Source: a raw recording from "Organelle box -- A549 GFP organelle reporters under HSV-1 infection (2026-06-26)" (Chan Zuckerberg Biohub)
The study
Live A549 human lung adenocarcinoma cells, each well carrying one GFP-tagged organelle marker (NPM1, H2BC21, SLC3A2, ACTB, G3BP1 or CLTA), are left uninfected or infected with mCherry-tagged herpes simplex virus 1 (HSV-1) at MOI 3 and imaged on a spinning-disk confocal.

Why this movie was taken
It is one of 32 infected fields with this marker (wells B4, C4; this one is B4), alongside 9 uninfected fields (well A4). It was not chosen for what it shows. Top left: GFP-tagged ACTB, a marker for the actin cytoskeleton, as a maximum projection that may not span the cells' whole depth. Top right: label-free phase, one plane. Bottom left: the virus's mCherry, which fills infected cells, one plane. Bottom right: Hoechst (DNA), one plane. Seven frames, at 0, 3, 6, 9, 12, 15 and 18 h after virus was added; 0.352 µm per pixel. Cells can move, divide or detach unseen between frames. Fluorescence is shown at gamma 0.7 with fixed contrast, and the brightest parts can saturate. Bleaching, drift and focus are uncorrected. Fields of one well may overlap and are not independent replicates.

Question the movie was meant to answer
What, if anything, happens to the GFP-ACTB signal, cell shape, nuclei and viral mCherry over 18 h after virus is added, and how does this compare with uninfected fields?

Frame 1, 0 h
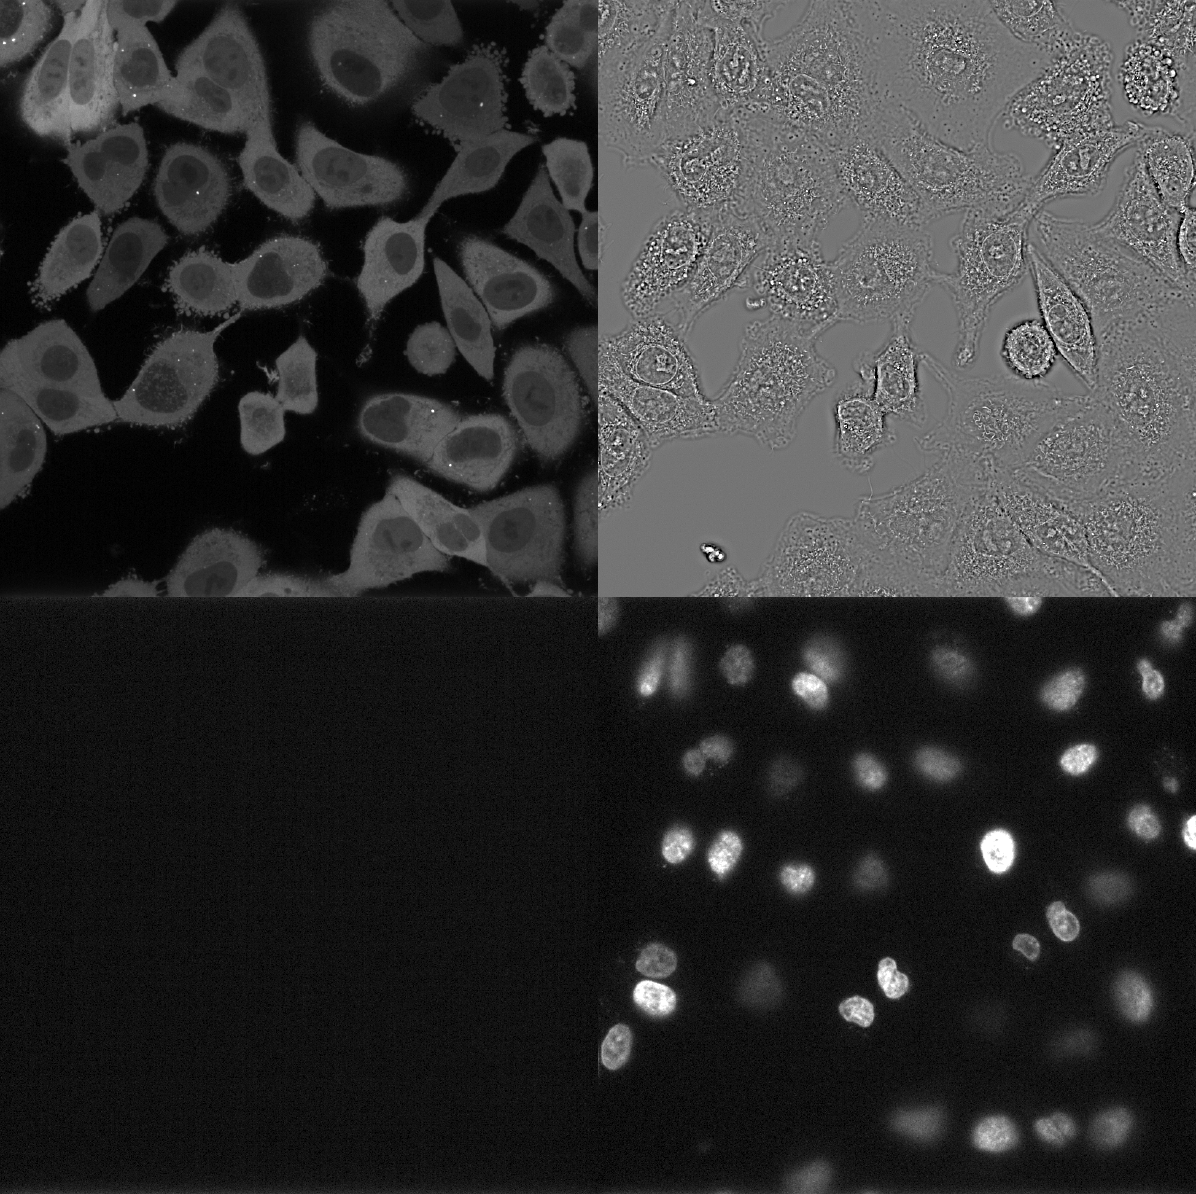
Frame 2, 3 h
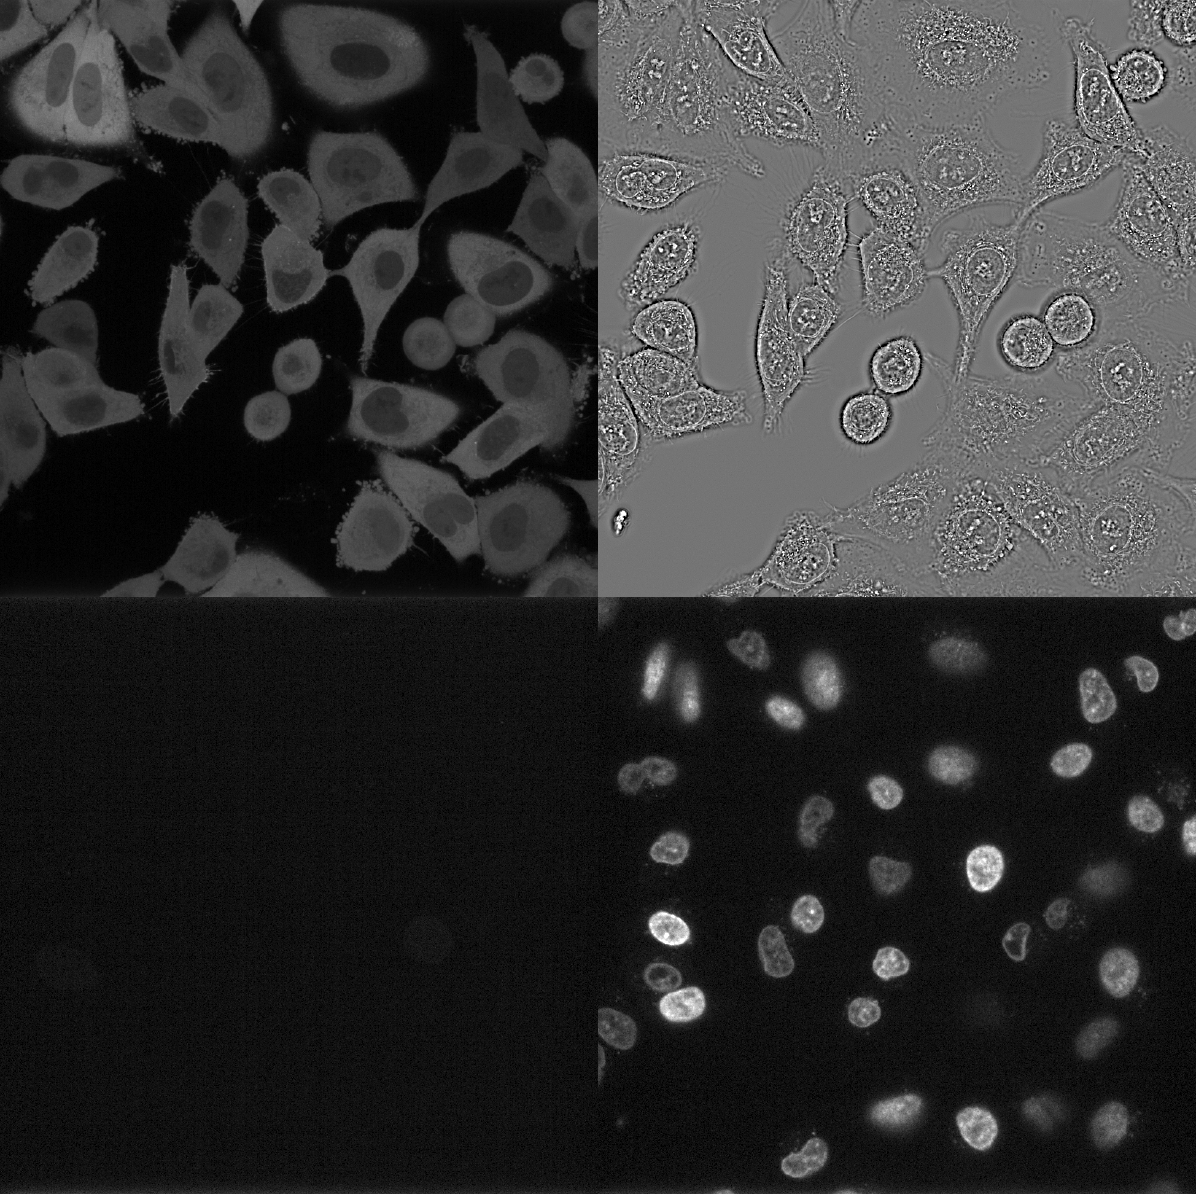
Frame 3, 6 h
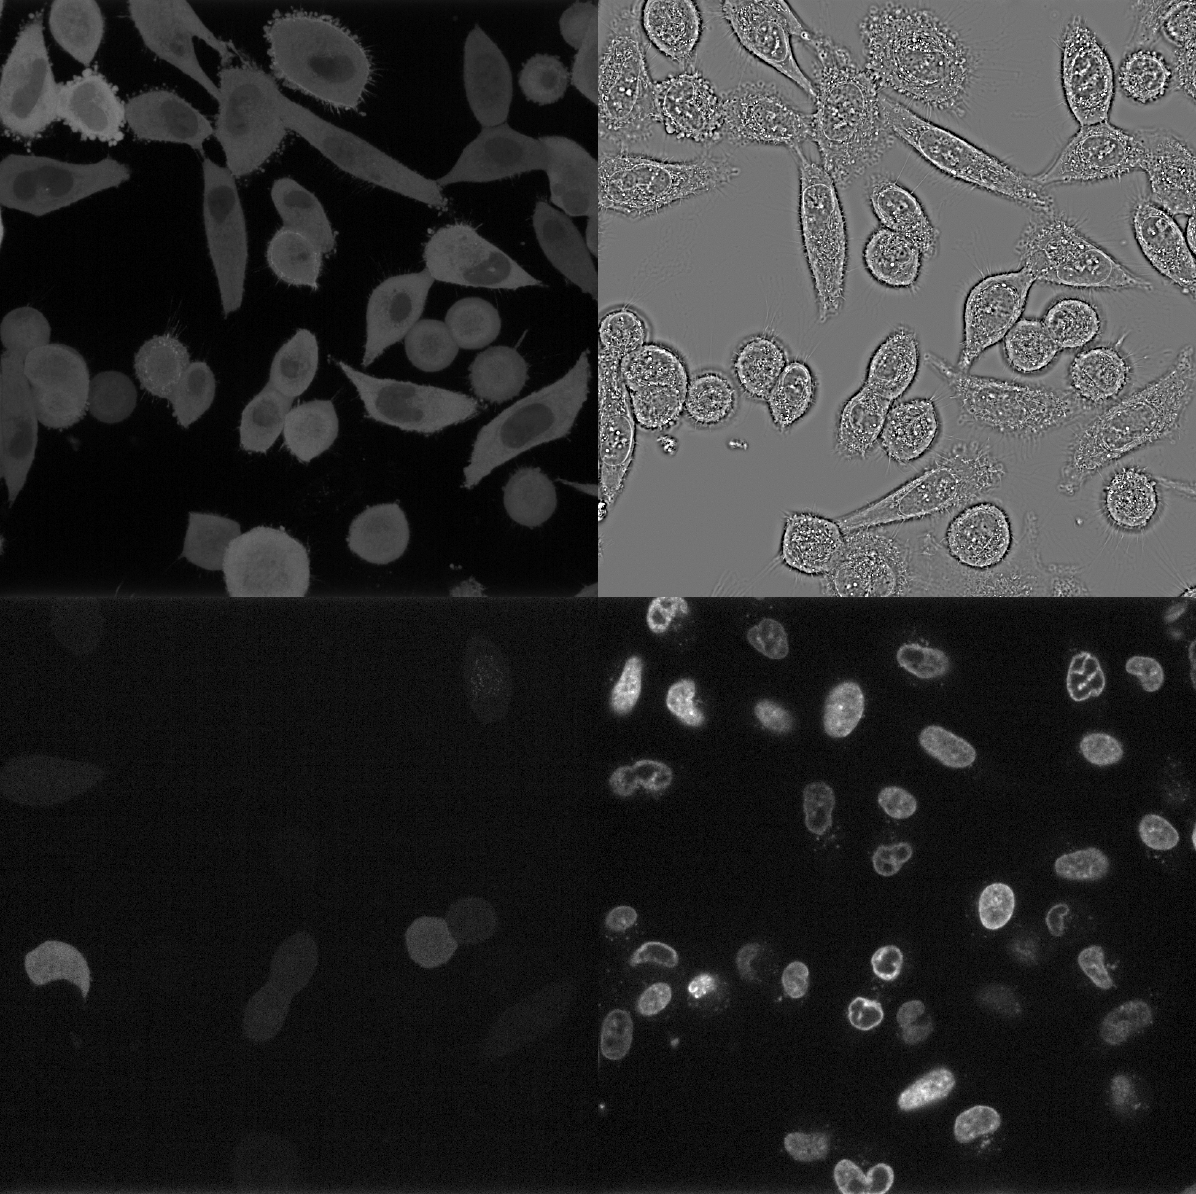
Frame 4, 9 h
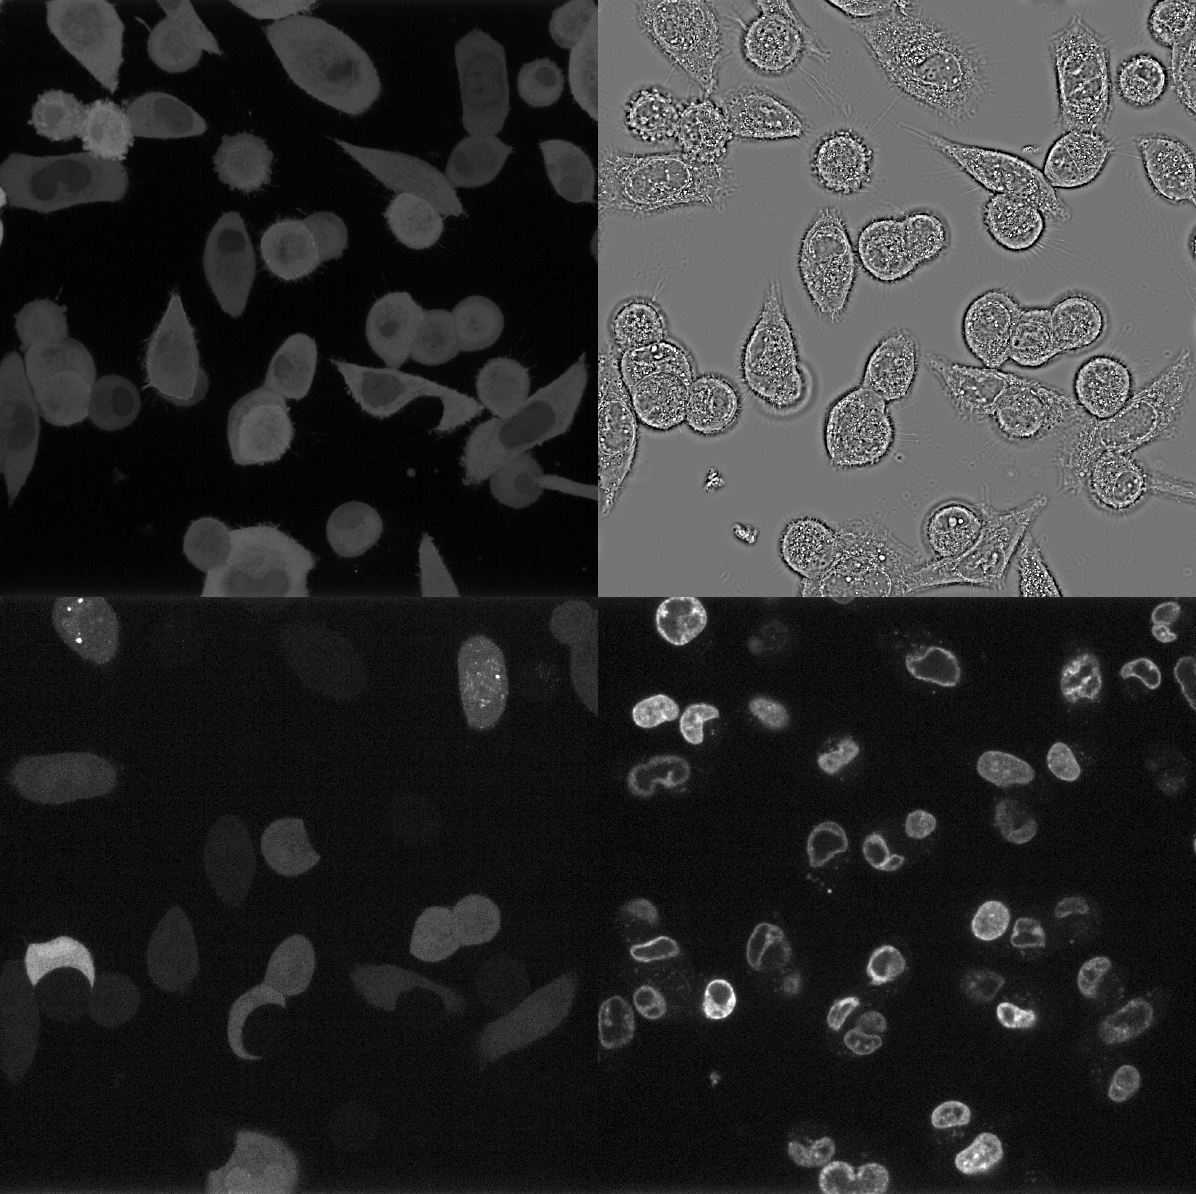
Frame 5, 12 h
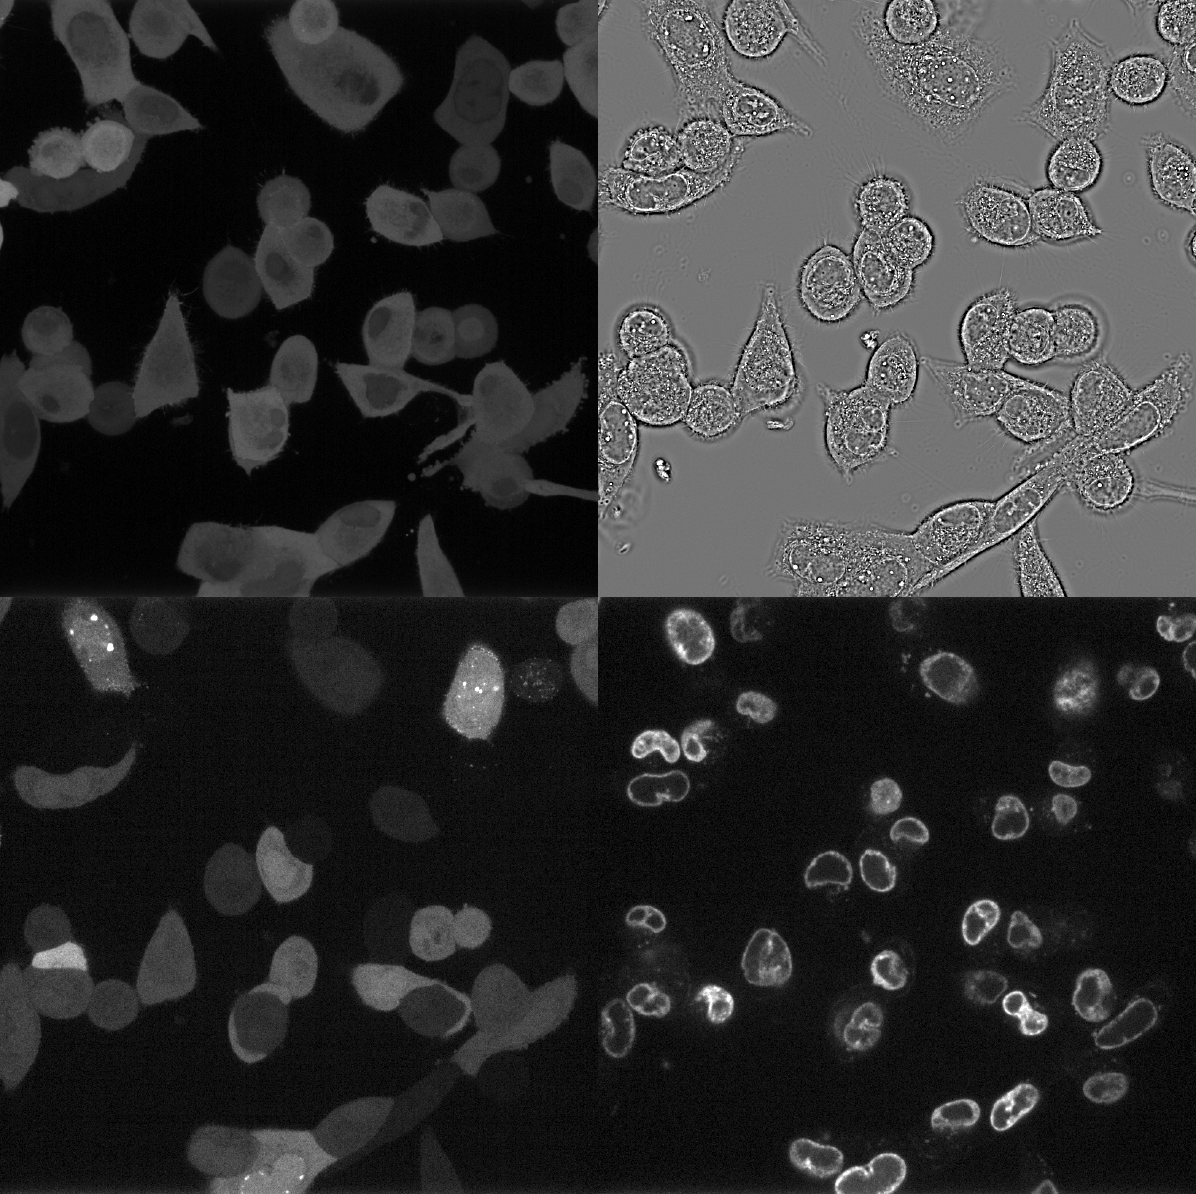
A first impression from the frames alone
Contraction mostly precedes visible viral reporter, then some infected cells respread. The cell layer opens mainly between 0 and 6 h, when mCherry is absent or faint. Later, some mCherry-positive cells with chromatin rims become angular, spindle-shaped or tailed again. Classical cytopathic rounding would be expected to increase with viral load, so this order is unexpected. Per the notes, sampled uninfected fields only spread. Possible causes are entry signalling, an inoculum effect, or immediate-early products driving a transient RhoA-type contraction. Alphaherpesvirus US3 kinases are known to promote actin disassembly and cell projections, which could explain late respreading, but this movie does not test that.

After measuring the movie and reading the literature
Herpes-infected cells shrink, then partly spread again
In four filmed fields of lung cells given herpes simplex virus, most cells pull in during the first 6 to 9 hours, usually before the virus's red marker can be seen in them, and about two thirds of the tracked cells later regain a little area, while cells in two fields of an uninfected well only spread.

Cause cannot be decided here: there is no mock inoculum, mutant virus or early viral marker, and the uninfected fields come from one other well.

What is seen is a change of shape in two steps. In the main field the area covered by cells falls from 0.60 to 0.37 by 9 h while the number of nuclei holds at 40-46. All four infected fields from two wells do this; both uninfected fields opened spread instead. Phase images agree, so fading GFP does not explain it. The GFP projection covers less of the flat cells at 0 h than phase does (0.60 against 0.73), so it is not what creates the loss.

Most of the contraction precedes visible mCherry. At 3 h at most 6% of nuclei are positive, at 6 h 20-42%. Of 41 tracked cells still negative at 6 h, 85% had shrunk since 3 h. From 0 to 3 h the shrinkage of negative cells is weak.

The first reader's entry or inoculum reading is less well supported than ordinary early rounding with a late reporter. The 31 cells red by 6 h were already smaller at 3 h than the 41 that turned red later, in four of four fields (p=0.0002), also after adjustment for focus and starting area. Against this, starting area differed, the 0-3 h change differed only borderline, and the few cells red at 15 or 18 h had been small for hours, so the lag varies.

The later regain is small. From 9 to 15 h, 64% of 104 tracked nuclei gain area, median about 11%; 36% do not, and there is no further gain by 18 h. Selected strips show the same cells passing from round to angular as they redden, but a phase roundness score does not recover in two of four fields. Nuclei also enlarge, cells stack and some may fuse, so part of the gain may be passive. Whether it follows each cell's infection clock is mixed: early-onset cells regain first from 6 to 9 h in four of four fields, yet gain from 9 to 12 h is independent of onset. Single mCherry planes, Voronoi areas, medians over changing sets of cells and 3 h gaps all limit this.

The nearest paper opened reports US3-dependent F-actin, up at 6 h and down by 12 h, in another cell line without tracked shape. The pUL7-pUL51 complex, which stabilises focal adhesions, is another candidate. Neither is tested here. What remains new is the per-cell order and partial regain, within four fields and an incomplete search.

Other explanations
1) Synchronous inoculum, medium or handling effect, about 15%. For: no mock inoculum, separate control well, same 0-9 h window in all infected fields, class medians all bottom near 9 h. Against: contraction differs between neighbours and relates to mCherry onset. 2) Entry signalling alone, about 10%. For: contraction precedes visible reporter. Against: many later-onset cells are still spread at 3 h and contract from 3 to 6 h; staggered entry could still produce this. 3) Smaller cells simply turn red sooner, or concentrate mCherry, about 15% for the onset link. For: starting area differs; a rounded tall cell fills the single mCherry plane better. Against: the link survives adjustment for starting area (n=53). 4) Imaging geometry as the whole cause, about 7%. For: single planes for mCherry and Hoechst; early-onset nuclei were in better focus at 3 h (p=0.003). Against: phase shows the contraction too, and the link survives focus adjustment. 5) Rebound from nuclear growth, swelling, fusion, stacking or track swaps, about 35% for the rebound. For: median nuclear area rises from 9 to 15 h in 4 of 4 fields (for example 135 to 171 um2 in main), stacked cells, several nuclei sharing one mCherry level, roundness score not falling in 2 of 4 fields. Against: strips show the same cells changing outline.

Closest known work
Nearest opened: PMC13431605 (passages): wild-type HSV-1 in N2A cells gives a US3-dependent biphasic F-actin response, +47% at 6 h, -46% at 12 h, -55% at 24 h. Same: an early phase near 6 h, reversed by 12 h. Differs: bulk phalloidin flow cytometry and fixed images, another cell type, no cell area or tracked shape. PMC5215335 (passages): pUL7-pUL51 localises to focal adhesions and helps infected cells keep shape; mutants round faster. Same: a viral brake on rounding. Differs: no rounding followed by re-spreading of the same cell. PMC10374626 (passages): fixed single-cell imaging; a more advanced 12 h subpopulation in HeLa is smaller and rounder, and cell size does not correlate with viral gene expression, which goes against a general size-expression link. Differs: no tracking. PMC5086611 (opening only): EHV-1 US3 and actin. Xiang et al. 2012, biphasic F-actin in HSV-1-infected neuronal cells, seen only in a reference list; not opened. Left as new: the per-cell order of contraction before visible reporter, and the partial area regain in the same reporter-positive cells.

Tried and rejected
Cell loss as cause of the opening: rejected, nuclear counts stable to 9 h in the main field. GFP threshold or bleaching: rejected, three thresholds and phase agree. Phase texture as a roundness score against mCherry at single frames: weak and inconsistent, and it does not recover after 9 h in 2 of 4 fields. Rebound aligned to mCherry onset: mixed; early-onset cells regain first from 6 to 9 h (p=0.012), but 9-12 h regain does not depend on onset (p=0.45-0.78) and class medians bottom near 9 h. The first onset test failed on syntax and was rerun. PMC13011426 had no match for morphology words. A last search on rounding and recovery could not run, so the novelty search is incomplete. No calls remained for further tests after review.

